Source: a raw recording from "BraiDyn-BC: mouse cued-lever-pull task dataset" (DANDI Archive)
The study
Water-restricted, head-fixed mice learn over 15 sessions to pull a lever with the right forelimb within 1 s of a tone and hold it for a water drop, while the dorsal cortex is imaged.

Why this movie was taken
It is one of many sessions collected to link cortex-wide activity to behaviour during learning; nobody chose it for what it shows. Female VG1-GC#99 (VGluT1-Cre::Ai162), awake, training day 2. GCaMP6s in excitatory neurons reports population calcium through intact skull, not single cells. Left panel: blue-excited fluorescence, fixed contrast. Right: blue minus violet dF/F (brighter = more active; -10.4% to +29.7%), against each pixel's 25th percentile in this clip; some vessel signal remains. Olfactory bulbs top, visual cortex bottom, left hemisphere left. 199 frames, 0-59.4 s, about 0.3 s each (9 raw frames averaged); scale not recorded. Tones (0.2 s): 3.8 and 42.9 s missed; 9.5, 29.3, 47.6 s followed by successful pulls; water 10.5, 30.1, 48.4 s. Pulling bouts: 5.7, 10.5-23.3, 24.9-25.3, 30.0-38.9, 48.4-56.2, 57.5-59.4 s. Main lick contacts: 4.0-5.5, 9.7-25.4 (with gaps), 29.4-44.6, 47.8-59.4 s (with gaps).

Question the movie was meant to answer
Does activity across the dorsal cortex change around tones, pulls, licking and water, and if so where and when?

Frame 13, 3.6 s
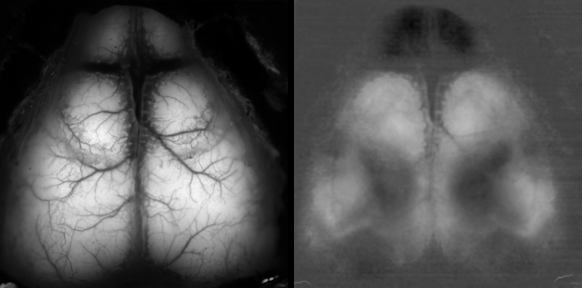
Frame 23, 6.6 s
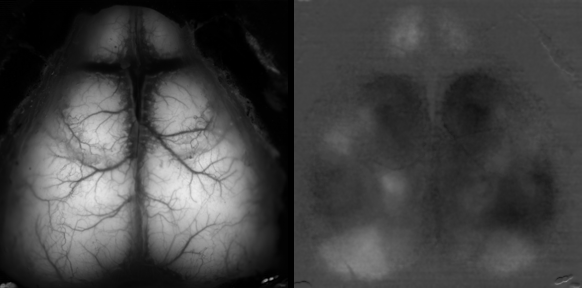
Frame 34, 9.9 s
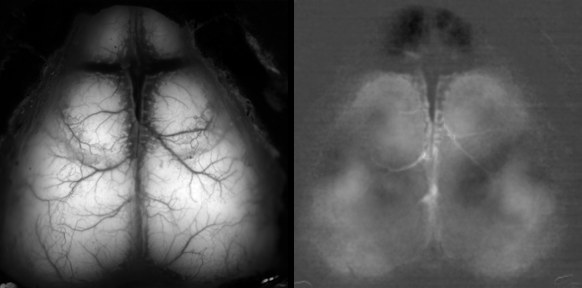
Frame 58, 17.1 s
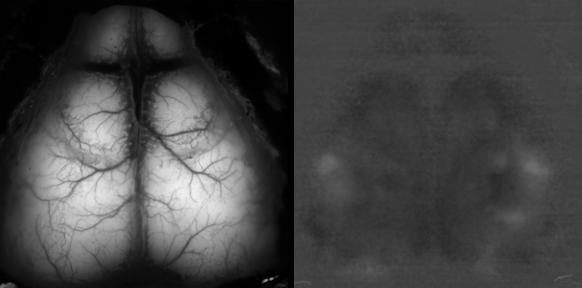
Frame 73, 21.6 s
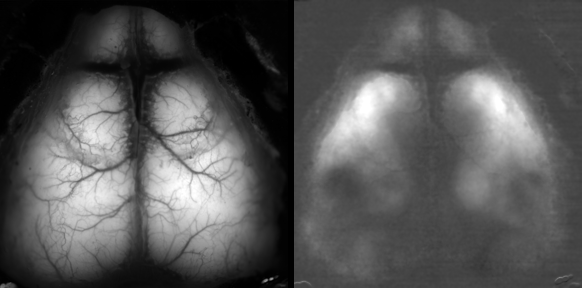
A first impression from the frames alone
Lick onset follows four of five tones by 0.1-0.2 s, including a missed one, as the cortical pause state ends. In the logs, main lick bouts start at 4.0, 9.7, 29.4 and 47.8 s, just after tones at 3.8, 9.5, 29.3 and 47.6 s. The tone scored as missed at 3.8 s therefore failed to give a rewarded pull but was followed by licking. In the frames, the medial frontal/posterolateral pattern of 3.6 and 47.4 s is replaced by flatter activity with a filled mouth-area trough by 4.8 and 48.3 s. The trough is likewise filled at 9.9 and 29.7 s. The 42.9 s tone fell during licking and brought no such reset. Inference: early in training the tone may trigger orofacial movement or startle before an instrumental pull, so the hit/miss label hides a tone response. This qualifies the notes' reading that neither missed tone did anything. Five tones are few, and the lag is short for a decision.

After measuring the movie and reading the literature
Tone starts licking, even on one missed trial
On training day 2 this mouse began licking within about 0.2 s of the go tone on all four tones that came while it was not licking, including one trial scored as a miss, and its cortex then changed much as it does at other lick starts; why it licked was not tested.

A thirsty mouse in a lever task can answer the tone by pulling the lever or by putting its tongue to the spout. The task scores only the first. What could not be tested is why this mouse licked: that needs face video, 30 Hz traces and the session's other trials.

What is seen is limited but clear. In this day-2 clip 4 of 4 tones that fell in a lick pause were followed by licking 0.1-0.2 s later. One of them, at 3.8 s, was scored a miss. The fifth tone, at 42.9 s, came during licking and changed little. On the three hits the licks came 0.6-0.8 s before the pull, hence before any water.

Tones in general are tied to lick onset. Across six movies licking began within 0.7 s after 27 of 28 pause tones, against 20.5% of tone-free windows matched for time since the last lick, and other windows agree. Most were hits with near-simultaneous pulls, so they do not show licking instead of pulling. Only five misses do bear on it: 4 of 5 had licks within 0.7 s, all in this mouse. That result weakens when the window is changed: 1 of 5 at 0.3 s, 3 of 5 at 0.5 s, and about p 0.05 at 0.7 s if pauses of 3 s are required.

The cortical part needs trimming. Orofacial cortex is quiet in pauses and recovers at lick onset. Licks without a tone do much the same in this mouse: the mean maps correlate at 0.84, above all 1,000 random-time sets. The miss at 3.8 s is the poorest match (0.44), because a brief cortex-wide flash in the tone's own frame disturbs it. The medial frontal and posterolateral pattern is not specific to tones: it appears at 27.3 s without one, was nearly absent before the 29.3 s tone, and on day 3 came before the tone. Part of the later brightness is midline vessel signal. Image motion, duplicates and drift do not explain the changes; averaging to 0.3 s hides any finer order.

The likeliest reason is training history. Mice were first rewarded for licking in a similar procedure; that it used this tone is my inference. A sound-evoked twitch remains possible.

The source paper describes the pre-training and, by caption, plots lick rate with tone times in one session; I found no licking on misses in the passages read. Carry-over licking in novices is published, as is performance hiding knowledge. What remains is a small caution: check misses for licking before treating them as no response.

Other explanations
1. Sound-evoked twitch or startle that brings the mouth to the spout. About 20%, perhaps as a contributor; untested without face video. FOR: short lag; sounds evoke small movements, some under 50 ms after onset (PMC9905016). AGAINST: contact periods of 1.5 s or more here, and lags of 0.4-0.7 s to day-10 misses.

2. Chance or scheduling of tones into pauses. Under 5% for tones in general (27 of 28 vs 20.5%), about 10% for misses alone, where counts are small and window-dependent.

3. Internally timed licking that would have begun anyway. About 10%, possibly partial. FOR: the frontal pattern can precede the tone (8.4-9.3 and 46.5-47.1 s here; 3.3-3.6 s on day 3 before a 3.8 s tone). AGAINST: it led to no lick at 27.3 s, and licking followed without it at 29.3 s.

4. Sensor or tone electrical artefact. About 3%. AGAINST: two misses had no prompt contact (day 10, 42.8 s, next onset 5.4 s; mouse #48, 1.8 s), and lags vary.

5. A separate tone-evoked cortical reset. Not supported: no reset at 42.9 s, similar maps for spontaneous licks. Frames of 0.3 s cannot exclude a brief auditory response, and the flash at 3.6-3.9 s is unresolved.

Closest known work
Nearest: PMC8285666 (opened). Wide-field imaging in head-fixed mice pre-trained to lick after a tone; novices kept licking on go and no-go trials alike (70.6% vs 71.1%, reaction about 0.29 s), and orofacial cortex suppression goes with withheld licking. Same: a pre-trained lick response carried into a harder task, and orofacial quiet while not licking. Differs: whisker task, no lever, suppression in a trained delay. Left as new: only that some lever-scored misses in this dataset contain prompt licking (4 of 5, one mouse).

PMC6517418 (opened): early in tone training animals respond to target and foil tones; includes a lever version; performance hides knowledge. Differs: lick spout withdrawn in the lever version.

PMC7332290 (opened): mice initially licked immediately after the cue, scored as errors, with mesoscale imaging. Differs: vibration cue, lick task.

PMC9905016 (opened): sounds evoke small stereotyped movements that explain visual cortex activity. Supports rival 1. Differs: passive sounds.

PMC13541488 (opened): Pavlovian then instrumental licking to one odour, with licking on misses, in orbitofrontal cortex. Differs: odour cue, no lever.

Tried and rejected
- A tone-evoked medial frontal burst: not supported, because the same pattern occurs without a tone at 27.3 s and before the tone on day 3; the 3.6-3.9 s flash itself stays unresolved.
- The same cortical state before all four tones: rejected, medial frontal was near -1% just before 29.3 s.
- Could processing have produced it? Lick times come from logs, not images. Averaging nine frames blurs order below 0.3 s; the per-pixel baseline and display floor clip the trough; blue-minus-violet correction leaves vessel signal. These limit timing and size but do not create the lick result. The clip is a one-minute excerpt with 5 of 171 trials.
- Motion, duplicate frames, background drift: negative.
- Uniform null for lick timing: replaced by one matched on time since last lick; window and pause length varied in a check.
- Pooled 27 of 28 as proof of licking without a pull: rejected, most are hits.
- A check returned no output and was rerun as a check.

